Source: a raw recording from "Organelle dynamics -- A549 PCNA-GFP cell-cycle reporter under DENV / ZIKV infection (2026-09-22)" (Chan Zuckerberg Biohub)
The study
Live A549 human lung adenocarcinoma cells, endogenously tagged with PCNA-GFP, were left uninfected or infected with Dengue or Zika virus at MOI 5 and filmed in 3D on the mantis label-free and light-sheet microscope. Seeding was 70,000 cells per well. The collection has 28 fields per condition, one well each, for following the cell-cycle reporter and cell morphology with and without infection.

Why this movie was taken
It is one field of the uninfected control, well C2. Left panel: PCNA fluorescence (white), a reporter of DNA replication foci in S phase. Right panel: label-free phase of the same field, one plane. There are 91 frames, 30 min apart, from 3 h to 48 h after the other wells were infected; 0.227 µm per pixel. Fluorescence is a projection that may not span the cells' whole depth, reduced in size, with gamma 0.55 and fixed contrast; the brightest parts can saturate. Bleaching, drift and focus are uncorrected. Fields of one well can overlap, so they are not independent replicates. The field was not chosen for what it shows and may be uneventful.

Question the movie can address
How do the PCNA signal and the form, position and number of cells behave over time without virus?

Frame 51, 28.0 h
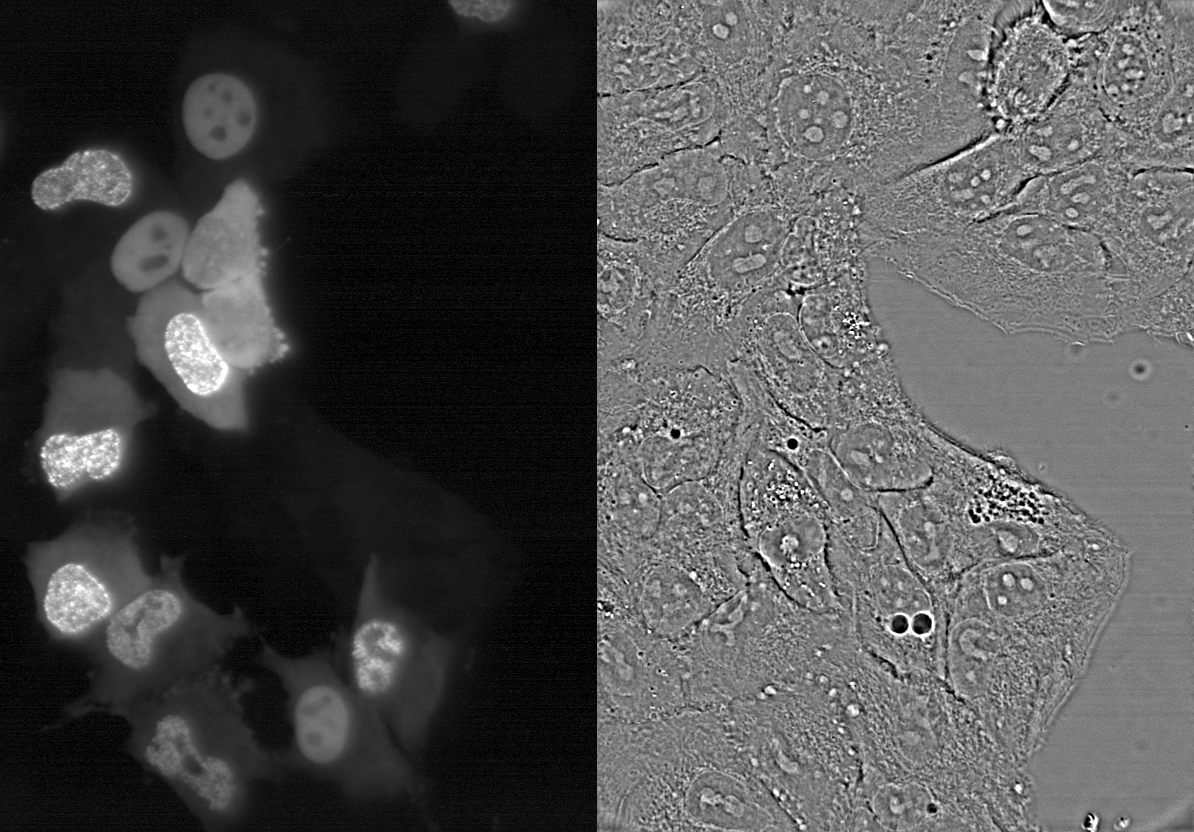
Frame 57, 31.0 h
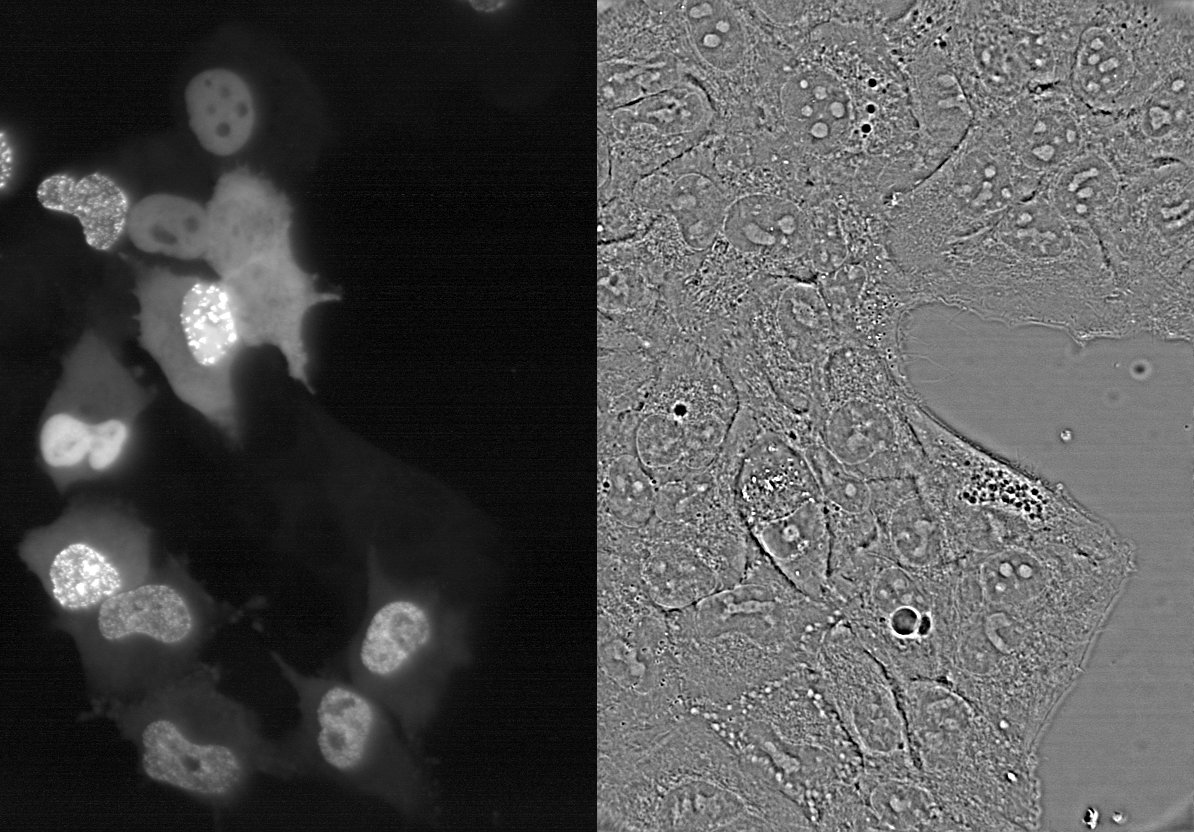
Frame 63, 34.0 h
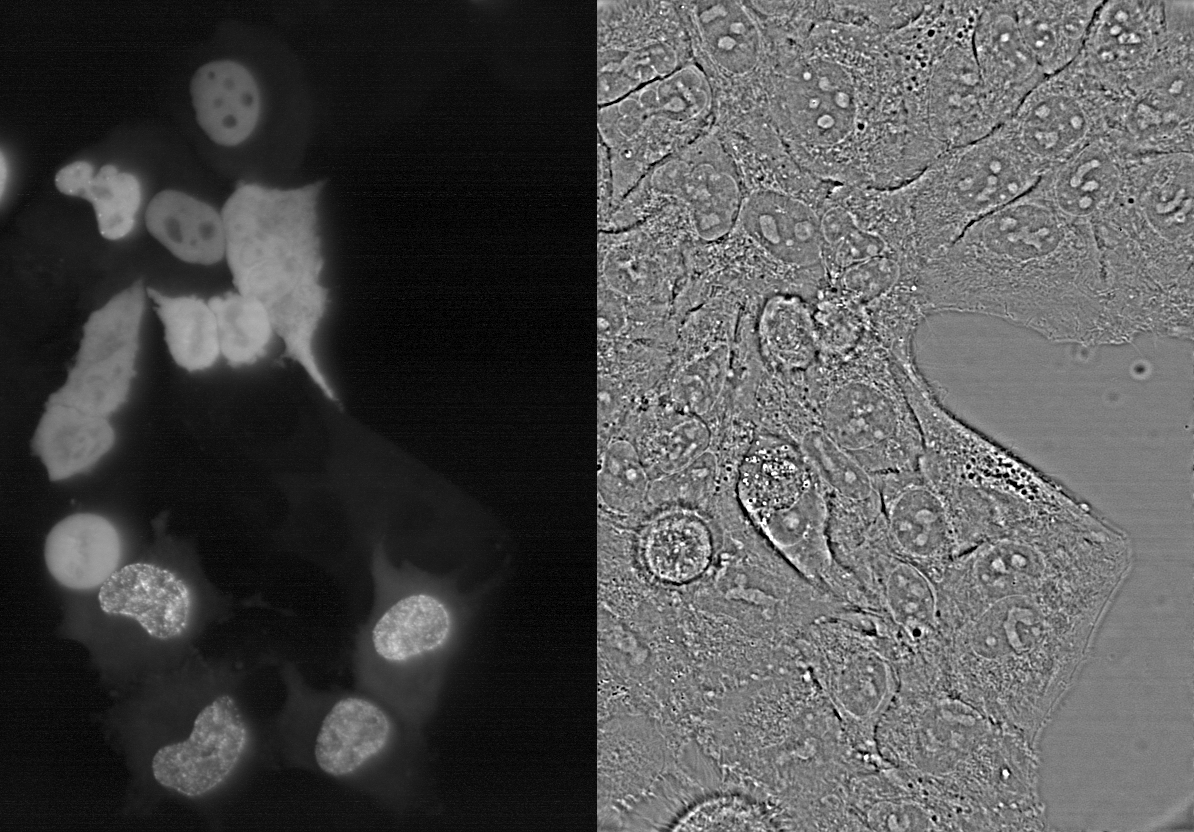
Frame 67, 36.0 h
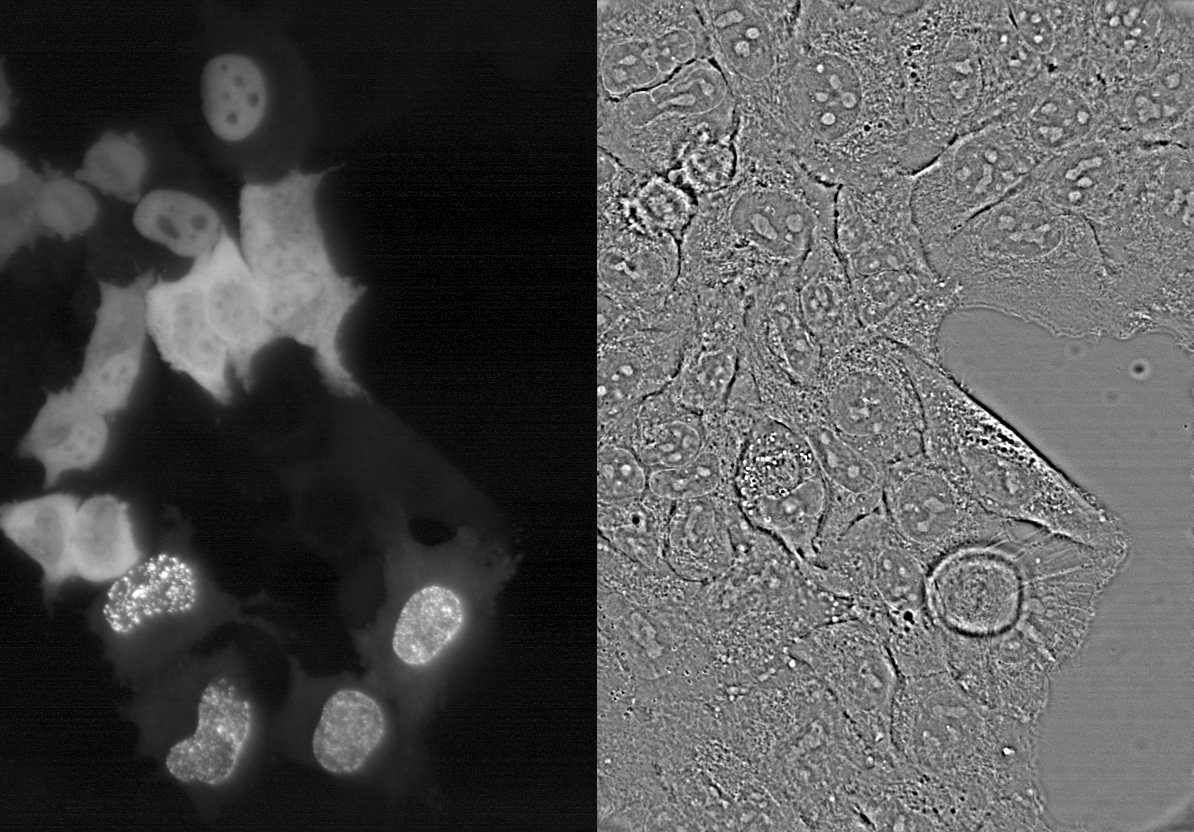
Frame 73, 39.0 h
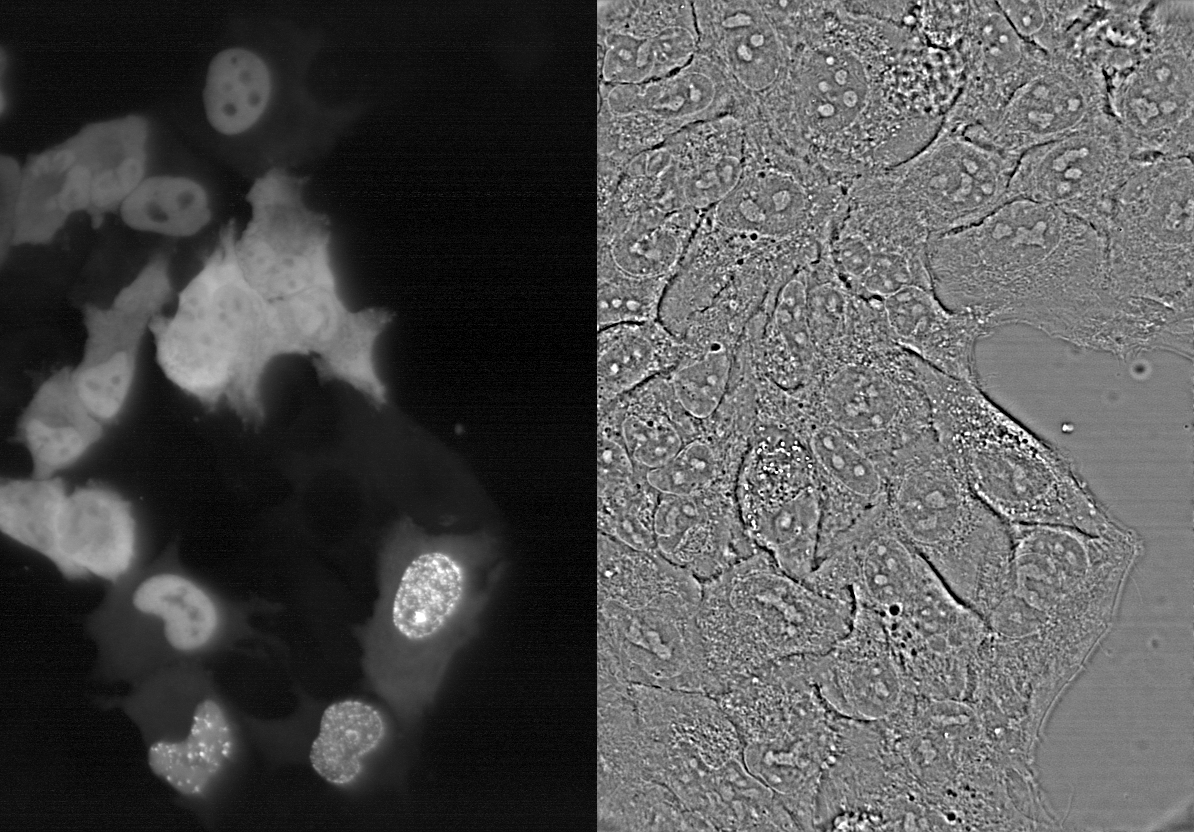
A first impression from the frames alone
None of these ten second-generation daughters starts replication before the movie ends. Seen: no foci appear in these cells by 48 h, giving G1 of at least 12 to 21 h. In the first generation, lower-family cells entered S about 6-10 h after birth and the brightest cell's daughters about 11 h after birth. Inference: G1 may lengthen or cells may exit the cycle as the sheet fills, as cumulative light dose rises, or because stress from a long maternal S phase is passed on (p53-p21 is intact in A549). Crowding still allows mitosis, so the restriction may act at G1/S and not at mitotic entry.

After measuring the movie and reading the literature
Late-born cells stall before copying their DNA
In this uninfected film none of ten cells born in its second half starts copying its DNA before the end (12 to 21 hours), although 16 of 29 cells born earlier in five films of the same well did so within 10 hours; two other films repeat the stall and two do not, and the cause is untested.

The pixels bear out the reader's ten cells: 10 of 10, born at 27-36 h, stay smooth to 48 h. An index of bright points gives 0.035-0.13, against 0.21-0.48 for cells plainly in S phase. Two of the ten sit slightly above the G1 range, and the index missed one saturated nucleus, so the verdict rests on the eye as well.

The cause is another matter. Testing whether generation matters needs second-generation cells in fields that do not stall, and there are none with enough follow-up: all 18 followed for 10 h or more lie in the three stalling fields. With field held fixed, second-generation cells do not differ from other late-born cells (z 1.27). The tests for quiescence, p21, damage or light dose need stains or dark controls that do not exist here.

What is seen is a slower start late in the film. In five uninfected fields of one well, 26 of 29 early-born cells entered S phase, 16 by 10 h. Of 40 cells whose mother's birth was filmed, none did, 18 of them followed for 10 h or more. This survives using one cell per sister pair, ±1 h error, field stratification and dropping any field. The reader's contrast was still too clean: two early sisters were left out, one waiting 37.5 h and one never replicating in 43 h.

It is not universal. In 0178 and 0112, 9 of 13 cells born at 28-41.5 h to mothers of unseen birth entered S phase, eight of them in 6-10 h. They shared well, clock and schedule, and mothers with equally long S phases. Elapsed time, a uniform light dose or a long maternal S phase is therefore not enough. Crowding is suggestive for main against 0112, but 0080 and 0099 look like 0178, and open space sorts the fields the wrong way.

Could the processed data have made it? The projection, gamma and compression could hide weak foci in a bright, tall cell. But first-generation ancestors of these very cells showed foci under bright cytoplasm, one main-movie cell showed them at 42.5 h, and stalled cells in 0080 and 0099 are dim with clear nuclei. The projection may miss part of a nucleus; it is unlikely to do so for 12 h. Ending at 48 h does censor: six of the ten are seen for only 12-14 h.

Nearest opened paper: PMC11876327, which already reports a p21-dependent prolonged G0/G1 state in PCNA-tagged A549 cells. New here is only its late, field-by-field rise. Scoring was unblinded, fields may overlap, and the field contrast was found after the fact. The archive's lineage graph over 28 control fields would decide it.

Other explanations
1. Local crowding (about 0.3, part of the best explanation). For: in 68 µm windows around late-born cells at 41 h, main looks most crowded (roughly a dozen nuclei by eye) and 0112 least (about 3-7). Against: 0080 and 0099 (stall) and 0178 (no stall) look alike, roughly 8-10 nuclei; open area goes the wrong way, main and 0099 keep about 6% at 43 h and stall, 0178 and 0112 close fully and do not. Rough counts, not a test.
2. Cumulative light or spent medium as sole cause (0.12). Against: 8 cells of the same well and clock time enter S in 6-10 h. Light dose per field unknown.
3. Long maternal S phase as sole cause (0.08). Against: mothers in 0178 and 0112 with S of about 15-17 h had daughters entering S at 7.5-10 h (one daughter at 19.5 h), against 13.5-16.5 h for main-movie mothers.
4. True generation-linked arrest (0.1). For: 0 of 40. Against: field-stratified comparison z 1.27; 4 late-born cells of unseen-birth mothers stall too in main and 0080.
5. Follow-up too short (0.15 as full account). Six of the ten cells are followed only 12-14 h, and some early cells took 19-43 h; but 24 of 29 early cells were in S by 14 h against 0 of 12 followed that long.
6. Foci hidden by display, bright cytoplasm, focus, bleaching or projection (<0.05): see full report.

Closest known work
Nearest: PMC11876327 (passages opened): same cell line, endogenous mRuby-PCNA, single-cell timelapse; 14/48 control A549 cells leave mitosis CDK2-low (legend prints 20.8%), and p21 loss shortens G1 mainly by removing a prolonged G0/G1-like state. Same: long-G1 A549 cells without virus. Left as new: only that such cells come to dominate late in some fields of one well and not others.
PMC5364389 (passages opened): RPE1; S-phase damage raises p21 in mother G2 and daughter G1 and gives G1 arrest; sister G1 lengths correlate (R 0.53); three 488 nm exposures did not change G1 length. Differs: cell type, no late-time effect in the passages read.
PMC5464964 (passages opened): endogenous mRuby-PCNA; contact inhibition lowers PCNA in primary and non-transformed cells, not HeLa. No A549 in the passages read.
PMC10359942 (passages opened): RPE1 mothers short of glucose in G1 give mainly quiescent daughters through p21. Differs: deliberate withdrawal.
PMC12864836 (abstract only): model in which competitive cell-cell feedback lengthens G1.

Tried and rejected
Focus index as automatic S caller: fails on a saturated nucleus, so S entry was scored by eye. Open-area fraction as cause: ranks fields the wrong way. Local nuclear density: does not sort 0080/0099 from 0178. Long maternal S: contradicted by long-S mothers with quickly replicating daughters. Early group versus late-born cells of unseen-birth mothers: no difference (p 0.96; stratified z 0.14). Within 0178 and 0112: second-generation versus other late-born p 0.45.
Left out of the table, some against my contrast: a micronucleated cell in 0112 born about 23 h with no S by 48 h; a 0099 cell in G1 from 3 h to 30.5 h; the first main-movie pair (born by 3 h, S at about 9 and 18 h); cells lost off field. One aberrant pair in 0178 was kept as censored. Dengue field 0090: confounded by infection.

